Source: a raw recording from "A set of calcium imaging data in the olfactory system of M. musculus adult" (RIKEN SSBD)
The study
The authors use in vivo two-photon GCaMP imaging of sensory neurons, their axon terminals in olfactory bulb glomeruli, and mitral/tufted cells, to compare activity during nasal airflow and during odors at several dilutions.

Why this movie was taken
It is one of many trials, in a series with acetophenone or guaiacol under periodic or continuous airflow. It shows mitral/tufted cells in the olfactory bulb (dendrites in glomeruli, inferred) of a living mouse; the GCaMP variant is not recorded. File labels suggest acetophenone 1:100 and one artificial sniff per 0.6 s. Stimulus times are not recorded; odor onset near 54 s is inferred from other timing in the series, and odor end is unknown. Both panels show the same 509 x 24 µm strip, 0.66 µm per pixel. Top: gray fluorescence, lightly smoothed. Bottom: dF/F against the mean of 47-52 s, blurred by 4 µm: black no change, red +30%, yellow +80%, white +150% or more, blue -25%, cyan -50%. The 207 frames are 0.106 s apart, each the mean of 3 scans, covering 47.0-68.8 s of a 76 s recording. There is no motion or bleaching correction, so drift, focus change or fading can also alter the colors. The trial was not chosen for its content and may be uneventful.

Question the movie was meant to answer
Does the calcium signal change with sniff-like airflow or with odor, and if so when, where along the strip, and in which direction?

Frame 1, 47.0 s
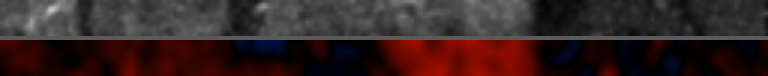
Mitral and tufted cells, the olfactory bulb's output neurons, each send an apical dendrite into one glomerulus, where its tuft receives glutamate from sensory axons that share one odorant receptor. Periglomerular and short-axon cells shape that input, so a tuft's calcium can rise with excitation or fall with inhibition. In other work, airflow alone drives sensory axons in about half of glomeruli, probably through mechanosensitivity of the sensory neurons (PMC13116878); traces of odor in the air are another possibility. The trial asks how artificial sniffs, about one every 0.6 s, and then probably acetophenone from near 54 s, move GCaMP in these tufts.

The tufts are still in the presumed pre-odor period, yet they are not uniformly at rest. One domain about 90 µm wide, the size of a glomerulus, sits roughly 15-20% above its own 47-52 s mean and ends abruptly at a dim gap, as expected if its tufts share input their neighbours lack. The neuropil on the far side of the gap, and most of the opposite end, stays near its mean, with only faint elevation in the latter. Because this frame belongs to the baseline, the active glomerulus must be lower at other times in that window. Its calcium may be following a sniff or spontaneous activity; one frame cannot tell which.

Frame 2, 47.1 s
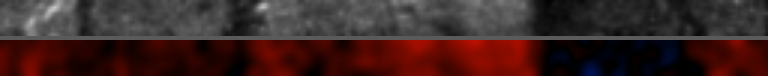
The tufts in the active domain hold their calcium, still roughly 15-20% above their mean, while weaker elevation, under 10%, now appears in other neuropil. It reaches about 90 µm into the tissue on the side away from the dim gap, and also the far end of the strip beyond the gap. The tissue just past the gap stays at or slightly below its mean, so the change is not a uniform brightening of the whole field.

If this is neural, a shared drive reaching several glomeruli, such as one artificial sniff, would fit better than activity spreading from tuft to tuft, because the far end rises with quiet tissue in between. Staggered timing could then come from differing input strength or periglomerular inhibition. That is a guess: the new elevations are faint, one 0.1 s step is close to frame-to-frame flicker, and a small focus shift could also act regionally. A repeat about 0.6 s later would support the sniff.

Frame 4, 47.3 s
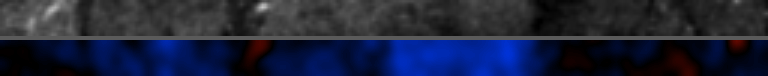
The tufts in the active glomerular domain lose their elevated calcium within about 0.2 s, falling through their mean to roughly 16% below it. The fall is steep and uniform between the dim gap and a sharp opposite border about 95 µm away, as expected if mitral and tufted dendrites of one glomerulus share an input that has just stopped. Neuropil farther from the gap also drops, but less; tissue just beyond the gap barely changes, and the far end loses its faint elevation.

Dropping below the mean need not signal inhibition: that mean includes the peaks, so this may be the trough of a sniff-driven cycle. Feedback inhibition from periglomerular cells could hasten the fall. Bright processes stay in place, arguing against large sideways motion, but a breathing-related focus shift could still contribute, since so fast a drop strains slower GCaMPs. If sniffs drive it, this domain should rise again by about 47.6-47.7 s.

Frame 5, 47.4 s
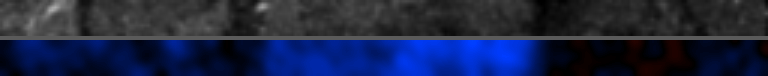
The tufts of the active domain are now near the bottom of their calcium decline: they sink only a little further, to about 20% below their mean, after the steep drop of the previous steps. The neighbouring neuropil on the side away from the dim gap is catching up, falling from about 6% to about 14% below its mean along some 90 µm. This neighbour was also the later of the two to rise, so its tufts may follow the same drive with a lag of one frame or less and a smaller swing, as expected if separate glomeruli receive inputs of different strength or timing. That is tentative on one cycle.

Tissue just past the gap still hovers around its mean, which argues against a field-wide loss of light. However, a bright process at the neighbour's outer edge also dims, so a slight focus shift could contribute to the fall there. No rebound has begun.

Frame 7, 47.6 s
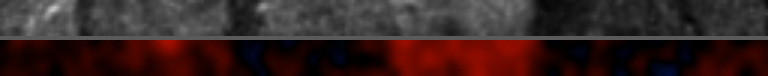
The tufts of the active domain refill with calcium on the schedule a sniff would predict. They climb from about 20% below their mean to near it in one frame, then to roughly 15-20% above it at 47.6 s, about 0.5-0.6 s after the earlier high. This supports rhythmic drive by artificial airflow rather than random spontaneous activity, though it is only one repeat.

The adjoining neuropil is still about 7% low when the active domain has recovered, and only now reaches its mean, repeating its lag. The next domain farther from the gap rises together with the active one, skipping that neighbour, so glomeruli probably share a drive but answer it with their own timing, rather than passing activity along. Tissue just past the gap stays near its mean.

A small dark, rounded profile shows more clearly near the active domain's inner border; brighter surrounding neuropil may reveal it, but a rhythmic focus shift remains possible.

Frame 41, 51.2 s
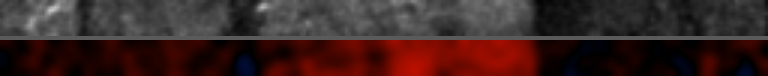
The tufts are still in a steady, sniff-paced rhythm, with no lasting shift several cycles later and before the presumed odor. The active domain still swings between roughly 18% above its mean and 20% below it, so its response shows no clear adaptation or build-up. It crosses most of that range in about 0.2 s in either direction, with a cycle of 0.60 s, which makes random spontaneous activity an unlikely source. In companion trials with continuous airflow the same domain has no such rhythm before odor, which further ties it to the airflow pulses.

The glomerular differences in timing also persist. The neighbouring neuropil is still about 6% low when the active domain is back above its mean, then overtakes its own mean one frame later; over ten sniffs it lags by about 0.04 s on average. The domain beyond that neighbour rises early, with a smaller swing. Different input latency or local periglomerular inhibition could set that order. A pure focus shift explains such a repeatable lag less easily, though motion locked to the airflow is not excluded. Tissue past the dim gap barely takes part.

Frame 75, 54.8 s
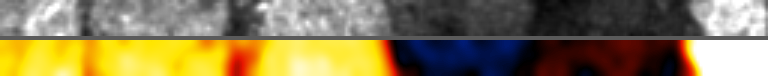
Odor has very probably reached the nose, and the tufts now respond glomerulus by glomerulus rather than in the shared sniff rhythm, which ran unchanged until its last ordinary peak at about 54.2 s. The glomerulus at the far end, beyond the quiet tissue past the gap, leads: it goes from just below its mean to roughly 105% above it in one frame at 54.6 s, then passes 150%. The neighbour and the domains beyond it follow about 0.1 s later, reaching roughly 85-105% by 54.8 s. Strong receptor input would explain the early lead.

The formerly active domain does not share this surge. It bottoms at about 23% below its mean, little deeper than its usual trough, and is still about 6% low at 54.8 s, when a normal sniff would have brought it to its peak. Its rise is therefore late; whether the tufts are also being suppressed cannot be told from one unfinished cycle. Lateral inhibition through short-axon and periglomerular cells, or altered sensory timing, could delay it. Sharp, stationary borders between such different responses make a focus shift unlikely. Tissue past the gap rises only faintly, perhaps from scattered light.

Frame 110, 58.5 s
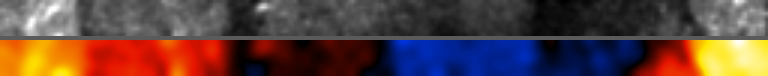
The odor response sorts the glomeruli over several sniffs, and suppression of the formerly active domain builds up rather than starting at once. Its tufts first answer odor with late but full peaks, about 22% above their mean at 55.0 s and 28% at 55.6 s, exceeding the pre-odor 18% yet arriving roughly 0.15 s behind the old schedule. Only then do the peaks sink, to near the mean at 56.2 s and about 13% below it by 58.0 s, with troughs near 30% below and less than half the former swing. Inhibition that accumulates across sniffs could do this, as could weakening sensory drive; in other work, suppressed tufts nearly always also lost glutamate input (PMC8059884).

The neighbour's rise is brief: its peaks fall from about 105% through 43% and 23% to about 10%, a near-normal sniff swing, by 57.3 s. It keeps its schedule, so it now leads the delayed domain. Far-end pulses shrink from beyond 150% to about 110%, with troughs near 45%. The two domains beyond the neighbour stay elevated, the nearer one now peaking about 0.25 s ahead of the outermost. Adaptation, terminal inhibition or waning odor could each cause these declines.

A small patch beside the far glomerulus starts only after 55.0 s, climbs to about 45% by 56.3 s and pulses about 0.2 s later than its neighbour, so it is a separate response. Tissue past the gap sinks by about 5-10%.

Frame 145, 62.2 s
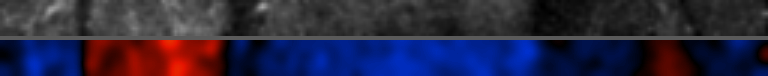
The odor drive has probably ended in most glomeruli. The far-end glomerulus and the outermost domain at the opposite end give their last pulses at about 60.3 s, near 100% and 45%, then skip the next sniff and reach their means by about 61 s. At 62.2 s they sit about 5% and 10% below them with almost no sniff rhythm. Losing both elevation and rhythm fits withdrawal of receptor input; the undershoot could reflect receptor adaptation, lingering inhibition, or bleaching or drift.

The domain between the neighbour and that outermost one keeps a tail, still peaking at about 44% at 61.1 s and 35% at 61.7 s before sliding to about 17%. The patch beside the far glomerulus fades in parallel with this tail, outlasting the glomerulus next to it, so it is not simply scattered light from there. Slow odor clearance at high-affinity receptors may sustain both.

The formerly active domain, most suppressed near 59-60 s, is partly released as the far end collapses: its peaks climb from about 15% below its mean at 60.4 s to 5% below at 61.5 s, though troughs still reach 25%. Release while the tail domain is still active suggests that the tail domain is not what held it down. The neighbour's lead, roughly 0.1 s near 59 s, shrinks to about 0.03 s or less, so the timing change is also fading.

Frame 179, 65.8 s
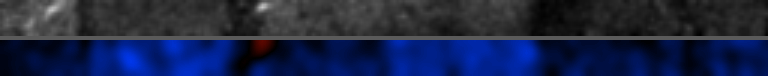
The last odor-driven activity has ended, and the glomeruli nearest the gap are returning to airflow pacing. The domain that kept the tail, with the patch beside the far glomerulus, reaches its mean at about 62.6-62.8 s and then falls to about 15% below it, staying almost flat through each sniff: its swing is about 2-3 points, against 17 before odor. Its receptors may be adapted after prolonged drive, or its tufts still inhibited. Bleaching alone would not remove its rhythm, and its neighbour still climbs slightly above its own mean. The patch has settled about 5-10% low, which fits slow odor clearance ending at both sites.

The formerly active domain is further released: it now peaks at or just above its mean, though its troughs remain about 26% below it, so its swing is near 28 points, recovering toward the earlier 39. The neighbour swings from about 20% below to 5% above its mean. The two now peak within about 0.03 s of each other, so the odor-reversed order has largely disappeared, as expected if it was a fading aftereffect.

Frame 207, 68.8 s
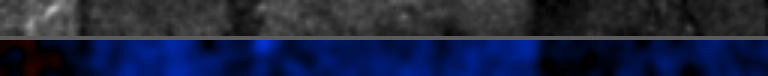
The glomeruli next to the gap have recovered about three quarters of their airflow response, although their original timing has not fully returned. Tufts in the formerly active domain now swing from about 25% below their mean to about 5% above it, roughly 29 of the pre-odor 39 points; their peaks have crept back above the mean from 66.3 s on. The neighbour peaks similarly, reaching up to about 8%, and both rise and fall in nearly the same frames, without its small old lag. Lingering changes in inhibition or sensory latency could explain this, but 0.1 s sampling limits the comparison.

Recovery is uneven. The outermost domain again follows sniffs weakly, from about 10% below its mean up to it, and the far-end glomerulus has regained nearly all of its small pre-odor rhythm, about 7 of 8 points. The domain that kept the odor tail stays about 8-16% low and has regained only about a third of its swing. That contrast favours local adaptation or inhibition over uniform bleaching. The bright process at the neighbour's edge dips for about a cycle near 68 s; sideways movement of the strip is well under 1 µm, but a slight local change of focus remains possible.

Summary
Mitral and tufted tufts in each glomerulus pool input from sensory axons sharing one receptor, while local interneurons adjust it. From 47.0 s, one glomerulus-sized domain beside the dim gap cycled every 0.60 s, from roughly 18% above its mean to 21% below, and its neighbour lagged by about 0.04 s. At about 54.6 s, presumably with odor, the far-end glomerulus jumped, passing 150% one frame later. The neighbour and the domains beyond it followed about 0.1 s later. The airflow-driven domain was first only delayed, by about 0.15 s, and still gave two strong peaks (55.0 and 55.6 s); its peaks then sank over several sniffs to about 13% below its mean by 58.0 s. The far-end response persisted as pulses that weakened, as adaptation, inhibition or waning odor could explain, gave its last at about 60.3 s and was gone by 61 s, probably when odor ended. Release of the airflow-driven domain began then. At 62.2 s one domain and a small patch still held calcium; both reached their means near 62.7 s and fell below. By 68.8 s the airflow-driven domain had regained about three quarters of its swing and the far end most of its small rhythm, while the tail domain had regained only about a third.

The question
The movie answers this partly: direction and place are clear, causes are not. Airflow probably drives the domain beside the gap, up and down, and its neighbour and other glomeruli more weakly (47.0, 47.4 and 51.2 s, repeating at 0.60 s); companion trials with continuous airflow lack this rhythm before odor. Odor-associated change begins near 54.6 s. It is upward at the far end, in the neighbour (for about 2 s) and in the domains beyond it (54.8 s). In the airflow-driven domain it is a delay followed by a gradual fall (54.8 to 58.5 s). The far-end rise ends near 61 s; another domain outlasts it (62.2 s). A repeat trial shows the same sequence. With continuous airflow, odor responses still pulse every 0.6 s or so, so the odor itself is probably pulsed and the rhythm during odor is not airflow alone. Without recorded stimulus times, a no-odor control or motion correction, odor identity, exact latency and some late negative values remain uncertain, and the percentages depend on the unsubtracted detector offset.

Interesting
1. The domain most responsive to airflow was suppressed during the odor period, but only after two full, late peaks, and recovered gradually. Lateral inhibition that builds up may quiet airflow signals while odor is coded; reduced sensory input is the alternative, and in other work suppressed tufts nearly always lost glutamate input too (PMC8059884). Suppression is fairly certain and repeats in a second trial; its mechanism is not. It is not fixed: in single companion guaiacol trials this domain was suppressed under pulsed airflow but excited under continuous airflow. Imaging sensory terminals alongside tufts, then blocking local inhibition, would separate the causes.

2. One domain kept its calcium for about 1.7 s after the far end had collapsed, then lost most of its sniff rhythm. High-affinity receptors may respond to lingering odor and then adapt. The sequence recurs in the repeat trial; with guaiacol the same domain stopped promptly, so the tail depends on the odor rather than on slow calcium clearance in these tufts. Varying concentration and measuring odor clearance would test it; tails in tufts but not terminals would favor a circuit origin.

3. The neighbour lagged the airflow-driven domain before odor, led it by up to about 0.1 s during odor, and then nearly matched it. The reversal arose mainly because the airflow-driven domain was delayed while the neighbour kept its schedule, so odor may reshape sniff timing in selected glomeruli. Confidence is moderate: the shifts are about a frame or less, but they hold over many sniffs and recur in the repeat trial. Faster, motion-corrected imaging would test it.

